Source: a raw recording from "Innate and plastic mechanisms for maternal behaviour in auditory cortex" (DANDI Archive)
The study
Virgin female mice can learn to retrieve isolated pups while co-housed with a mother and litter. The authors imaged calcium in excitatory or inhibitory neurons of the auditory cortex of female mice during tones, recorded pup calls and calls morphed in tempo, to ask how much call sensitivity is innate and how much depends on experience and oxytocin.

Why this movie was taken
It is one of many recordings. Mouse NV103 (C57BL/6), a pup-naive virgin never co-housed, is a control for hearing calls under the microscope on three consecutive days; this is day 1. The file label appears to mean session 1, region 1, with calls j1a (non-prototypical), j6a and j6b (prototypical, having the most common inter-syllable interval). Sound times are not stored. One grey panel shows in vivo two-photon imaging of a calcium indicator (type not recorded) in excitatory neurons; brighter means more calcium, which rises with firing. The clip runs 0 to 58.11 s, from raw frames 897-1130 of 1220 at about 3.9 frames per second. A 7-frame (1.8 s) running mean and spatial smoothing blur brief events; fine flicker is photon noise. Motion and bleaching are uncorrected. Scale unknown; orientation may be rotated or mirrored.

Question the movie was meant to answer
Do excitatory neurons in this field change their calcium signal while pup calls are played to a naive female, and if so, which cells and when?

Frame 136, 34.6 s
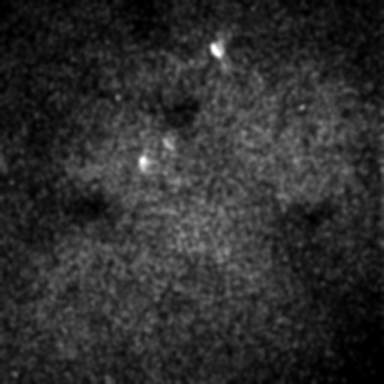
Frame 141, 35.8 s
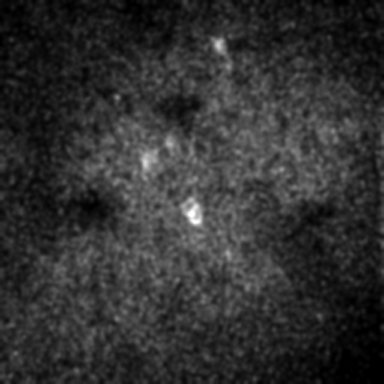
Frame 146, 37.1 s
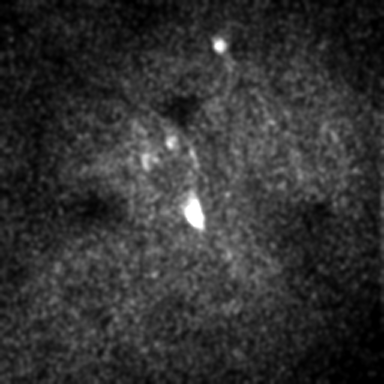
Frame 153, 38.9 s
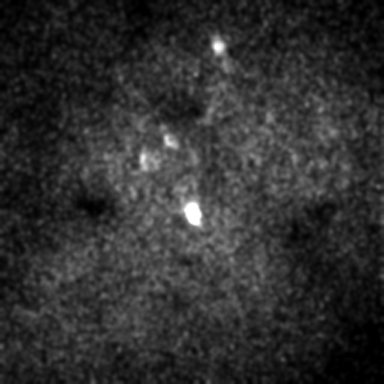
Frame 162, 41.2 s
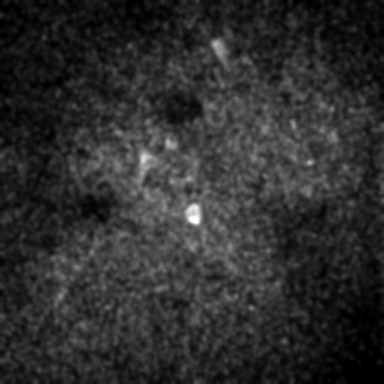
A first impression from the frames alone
Neuropil rise, tissue shift and onset of a previously unseen neuron all fall within about a second. Seen: near 35 s the neuropil rises broadly (about 10% by the notes), the tissue slips sideways by about a fifth of a soma width, and the fourth cell goes from undetectable to the brightest in the field. It stays intense to about 40 s, when the surroundings look nearly usual. Inference: an arousal, twitch or sound could drive both movement and firing, with the fourth cell a strongly recruited neuron. A change of slice could account for some or all of the neuropil rise. The persistence of the cell after the tissue returns argues that its calcium truly rose. No sound time is available.

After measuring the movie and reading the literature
Brain slip, brighter background, then one cell fires
In one naive mouse hearing pup calls, the imaged brain slipped slightly while the background brightened, and about a second later a previously invisible neuron lit up; the brightening cannot be separated from the slip, but the neuron's flashes look like real activity because it is also bright when the tissue is back in place.

What cannot be tested comes first: there are no sound times, body video, depth stack or calcium-independent label, so why the events happened is open.

What is seen. Near 35 s the background of this auditory cortex field brightens by 8-9%, the tissue slips by 3.6 px, and an unseen fourth neuron becomes the brightest object. Masking the neuron leaves the slip in place. After allowing for the 7-frame mean, neuropil and slip start together at frames 135-139, while the neuron starts at 140-143, about 1.3 s after the slip (range 0.5-2 s). The same averaging acts on all three signals, so it does not create the order, though it limits precision.

Is the neuron's calcium signal real? Very probably, from one cell and three bright episodes. Two of the three occur with displacement below 1 px. The first persists to frames 157-160, when the rest of the image matches the quiet period as well as two quiet periods match each other (0.67 and 0.67). It then goes dark and bright again in similar images. The neuron also stays dark in a second, larger slip, but that check is weak: its image resembles the first event no better than it resembles quiet (0.46 and 0.47), so the planes were not matched.

Is the neuropil rise real calcium? Not separable. All three slips found in this field, including one in rec_15980650, come with a rise of 6-13%, and the image changes beyond a lateral shift. That favours a partly optical origin. Against it, quiet frames show a weak opposite relation (r=-0.33), one of two vessels did not brighten in the first event, movement in 1107 hardly relates to neuropil (r=0.18), and neuropil rises without slips occur in 650 and 682.

Does slip or sound drive the neuron? Not shown. One of three slips is followed by this neuron, and one of its three episodes follows a slip; in 650 another cell, C, lights instead. Recording lengths hint at 40-frame trials, and three of five movies have neuropil locked to one phase; 665 does not, and the main movie does so only through the motion event. On that lattice the neuron starts near a trial mark, but the slips here start before it. The depositors report no call-responsive neurons in this region.

Auditory cortex neurons recruited around body twitches (PMC13326863) and motion-induced intensity changes (PMC7318612) are established. The source paper could not be read. The event is best taken as a probable movement with uncertain neuropil, plus genuine sparse firing of unknown cause in one cell.

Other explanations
1) D slides into focus, no calcium change: about 6%. Against: D bright in an image matching quiet, on and off at similar images. For: slip precedes D; depth was not measured.
2) Sound triggers D: about 25%. File lengths of 820, 1220 and 2020 frames suggest 40-frame trials (inference). Neuropil is locked to one phase in 3 of 5 movies tested (650 p=0.004, 736 p=0.004, 682 p=0.035); main p=0.018 but driven by the motion event (other epochs 0.51, 0.11, -0.68, -0.7%); absent in 665 (p=0.80). In 1107, not given that test, a 34-frame period fitted better. On this lattice D starts at phase 0.5-2, but both slips here start at phase 36, before the mark, while 650's starts at 39. Against: D is silent at the other marks before its onset here and in 650; its f170 flash is off the lattice; the depositors found no pup-call-responsive neurons in this region.
3) Movement or arousal recruits D: about 30%. The lag fits known twitch-related activity; 2 of 3 slips lack D.
4) Chance coincidence of a burst and a slip: about 39%.
5) Splice, laser change or bleaching as the main cause: about 2%; the dark corner stays at 21-23 units. This concerns the neuropil rise and is separate from the shares above for D.

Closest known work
Nearest: PMC13326863 (opened). Two-photon imaging of excitatory layer 2/3 auditory cortex; brief whisks come with body twitches and excite a minority of neurons (about 9% in AAF). Same: twitch-like event, few cells. Differs: whisker video, thousands of events, registered images. Left as new here: nothing established beyond one anecdote in a naive female.
PMC7318612 (opened): axial brain motion of several microns changes fluorescence during locomotion; same confound, but visual cortex boutons with measured depth.
PMC9905016 (opened): sounds evoke small body movements that predict visual cortex activity; same sound-movement confound, but electrophysiology.
PMC2214813 (not opened, abstract only): sparse sound responses in unanesthetized auditory cortex.

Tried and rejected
The first ROI for D was misplaced by about 28 px, corrected in a check.
The second slip as a matched-plane control for D: withdrawn, planes do not match.
Exact un-averaging of the 7-frame mean: noisy and spoiled by D's saturation; model fits used instead.
40-frame trials: noticed after viewing 650, so partly post hoc; fails in 665 and is not the best period in 1107.
Averaging and excerpting: the same 7-frame mean acts on all three signals and cannot create their order, but it blurs each onset over 1.8 s; a 58 s excerpt may hide other slips or D episodes. The 8-bit display ceiling clips D.

